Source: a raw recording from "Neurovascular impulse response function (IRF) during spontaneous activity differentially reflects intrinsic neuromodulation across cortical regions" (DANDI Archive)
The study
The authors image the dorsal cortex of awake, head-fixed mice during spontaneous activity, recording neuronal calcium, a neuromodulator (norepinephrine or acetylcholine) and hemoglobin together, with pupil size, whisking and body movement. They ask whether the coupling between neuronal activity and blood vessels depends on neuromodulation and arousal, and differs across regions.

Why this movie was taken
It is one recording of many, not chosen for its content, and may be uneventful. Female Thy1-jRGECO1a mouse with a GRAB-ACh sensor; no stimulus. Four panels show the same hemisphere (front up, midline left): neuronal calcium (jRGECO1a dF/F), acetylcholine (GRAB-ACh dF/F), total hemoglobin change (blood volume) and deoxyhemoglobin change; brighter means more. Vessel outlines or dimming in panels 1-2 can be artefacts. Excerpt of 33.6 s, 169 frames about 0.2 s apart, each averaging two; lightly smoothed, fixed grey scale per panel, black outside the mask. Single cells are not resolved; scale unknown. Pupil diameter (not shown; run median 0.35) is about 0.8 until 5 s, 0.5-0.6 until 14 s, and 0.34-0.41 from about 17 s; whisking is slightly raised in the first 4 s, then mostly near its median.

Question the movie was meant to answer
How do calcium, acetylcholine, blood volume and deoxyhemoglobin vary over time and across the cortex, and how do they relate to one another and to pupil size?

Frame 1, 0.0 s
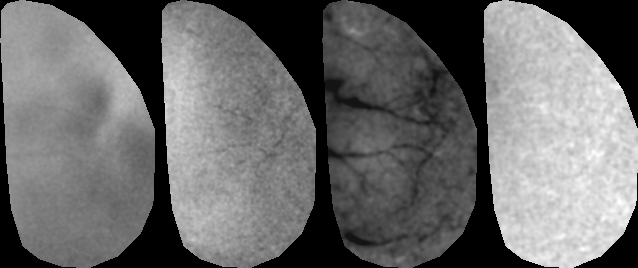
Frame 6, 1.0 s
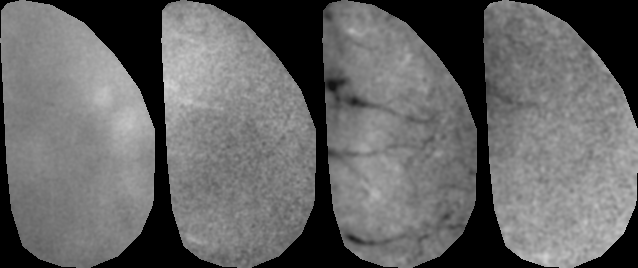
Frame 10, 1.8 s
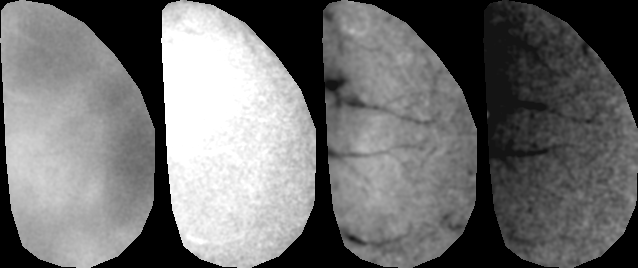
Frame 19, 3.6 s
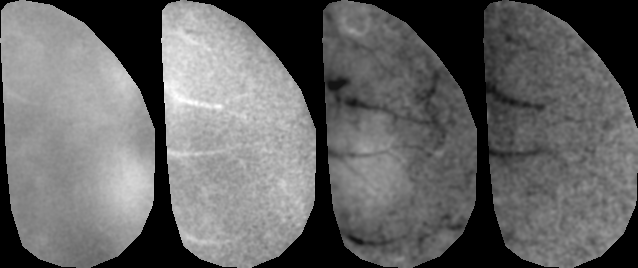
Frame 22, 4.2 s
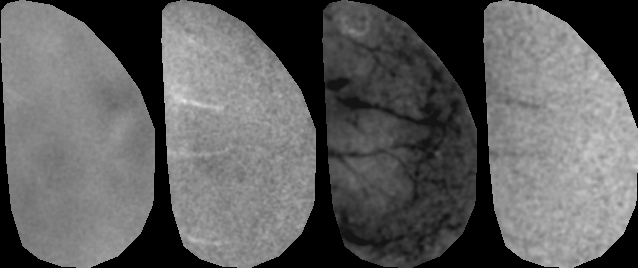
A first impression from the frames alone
The same small anterolateral spot is sometimes an isolated silent island and sometimes the focus of a burst. Seen: a compact low sits in nearly the same place at 0.0, 5.6, 6.6, 7.6, 11.4 and 21.4 s, often ringed by active neurons. At 1.0, 8.6, 15.8 and 24.8 s the brightest compact focus lies at about that place. A dead, poorly expressing or vessel-shadowed patch would not become the peak. Inference: this area switches between local suppression and burst initiation, like a local down/up state or a strongly inhibited hub, and does not simply follow the hemisphere. The notes list its lows and its bursts but never link them.

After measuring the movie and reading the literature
One small cortical area stands apart, both ways
In four recordings from three mice, one coin-shaped patch near the front side of the cortex varied most independently of its surroundings, sometimes left out of its neighbours' activity and sometimes glowing alone, which probably reflects a separate body-map area and was not shown to be an on/off switch.

What could not be tested comes first: body part, cause and inhibition. There is no atlas, scale, limb video or electrophysiology, and each clip lasts about 35 s.

The first reader saw one anterolateral patch that is sometimes a dark island and sometimes the brightest focus in the calcium panel. That is correct. Six of seven lows and all seven highs fall on the same place; the 5.6 s low is off. Mean-map centroids differ by under 2 px in a domain about 36 px across. The patch also has the largest spot-minus-ring variation of the field, 0.93% against at most 0.66% at 970 other spots.

It is a fixed place. It ranks first in 4 of 4 artefact-free clips from 3 mice: at the same pixel in another run of this mouse, and 19 and 22 px from the scaled position in two other mice. Two further movies have line or edge artefacts and do not count.

Averaging two frames, light smoothing and dF/F scaling cannot place lows and highs on the same spot in separate runs, but they can hide fast leads and brief silences. Above baseline means above the run's baseline, not an absolute firing rate. The excerpt was chosen for pupil change. A fixed gain difference could enlarge the swings, but predicts a low ring at lows, and the ring is at its 47th-68th percentile.

The switch and initiation readings are not supported. In this clip the spot at lows is at its own local mean while the ring is up 0.78%, mainly laterally. Against my reading, the spot truly dips in 2 of 4 clips (-0.43, -0.49%), where it is among the darkest cortex. Lows do not predict highs when pooled (p 0.55; planted rebound p 0.015), but do in 1 of 4 clips (p 0.010). My first version of that test had no power and is discarded. The unimodal histogram excludes only widely separated states. An average spot lead of 0.05 s or more is excluded.

Best explanation, 72%: a discrete body-part module, with independent input added to activity shared with its surround (r 0.86-0.94). Forelimb S1 is a guess from layout.

The nearest opened paper, PMC7026117, already describes spontaneous motifs in limb and whisker areas; PMC7179949 separates upper-limb and mouth components. The source abstract and record do not mention the spot; the full paper was not found. Left as new, modestly: one spot ranks first in local independence in these 3 mice. Competition with the lateral neighbour remains open.

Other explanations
1. Local suppression or up/down switch: about 13%. For: true decreases in 2 of 4 clips; in 1 of 4 clips (16123984) lows are followed by larger highs than in surrogates (p 0.010). Against: pooled over 4 clips no excess (0.90 v 0.92, p 0.55; a planted rebound after half of the lows is detected when pooled, p 0.015); spot at its own local mean in the main clip. Unimodality (Silverman p 0.39-0.69) is weak evidence: the test reliably detects only states 4 within-state s.d. apart and misses most at 2-3. BIC prefers two Gaussians to one (457 v 467), which skew alone can give.
2. Burst-initiation hub: about 4%. Mean ring lag is -0.007, -0.002, -0.009, -0.006 s in 4 clips; the same test reads +0.03 when the ring is delayed by 0.05 s and +0.08 to +0.09 at 0.1 s. So an average spot lead of 0.05 s or more is excluded in these clips; rarer or faster leads are not.
3. Higher indicator expression or gain there: about 10% as sole cause, possible contributor. For: slopes over 1; expression similar across mice of a line. Against: pure gain predicts low ring at lows; ring is at its 47th-68th percentile.
4. Vessel shadow, dead patch or haemodynamic artefact: about 1%.
5. Arousal gating: pupil correlation -0.28, 0.12, 0.26, -0.13, coarse 1.3-1.5 s bins; not supported.

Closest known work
Nearest opened: PMC7026117 (passages read): voltage imaging finds spontaneous motifs within forelimb, hindlimb and whisker areas resembling sensory responses. Same: body-part areas activate alone without a stimulus. Differs: voltage dye, template matching, no spot-versus-ring measure. Left as new: one fixed spot ranks first for local independence, with both lows and highs, in 4 clips from 3 mice.
PMC7179949 (passages read): LocaNMF splits widefield calcium into atlas-localised components, including upper limb (lever grab) and mouth (licking). Same: separable neighbouring modules. Differs: task mice, no ranking of spontaneous local variance.
PMC10097678 (passages read): evoked widefield map of forelimb S1; paw tactile peak consistent across 7 mice.
PMC5328594 (passages read): spontaneous activity motifs and spike-triggered maps; forelimb, mouth and nose S1 listed separately.
PMC11177117 (passages read): jRGECO1a plus GRAB-ACh widefield system; no hotspot in passages read.
PMC6181368 (passages read): Thy1-jRGECO1a expression similar across mice of a line.
PMC6596702, PMC3928052: not in the open collection; titles only.

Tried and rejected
Low-predicts-high within 2 s (p 0.38, 0.18, 0.78, 0.78) is discarded: it failed to detect a planted rebound in 4 of 4 clips (p 0.13-0.46). Its replacement also misses the planted rebound in 3 of 4 single clips and works only pooled; real p by clip (main, 16123973, 16123984, 16123992) 0.545, 0.485, 0.010, 0.978. Bimodality: weak test. The lag estimate breaks down for a full 0.2 s shift. Ranking failures: main second half with the 20-32 px ring, and 16123984 with variance normalised and the 10-15 px ring. In 16123984 the spot is at the mask edge and only 68% of its ring is in the mask. GRAB-ACh spot-minus-ring correlates 0.67 with calcium at zero lag: local ACh or crosstalk, not pursued. Hand-picked spots in rec_16124030 and rec_16124008 were not counted. Tests that could not be run: atlas registration, paw or mouth video, electrophysiology, the full run.

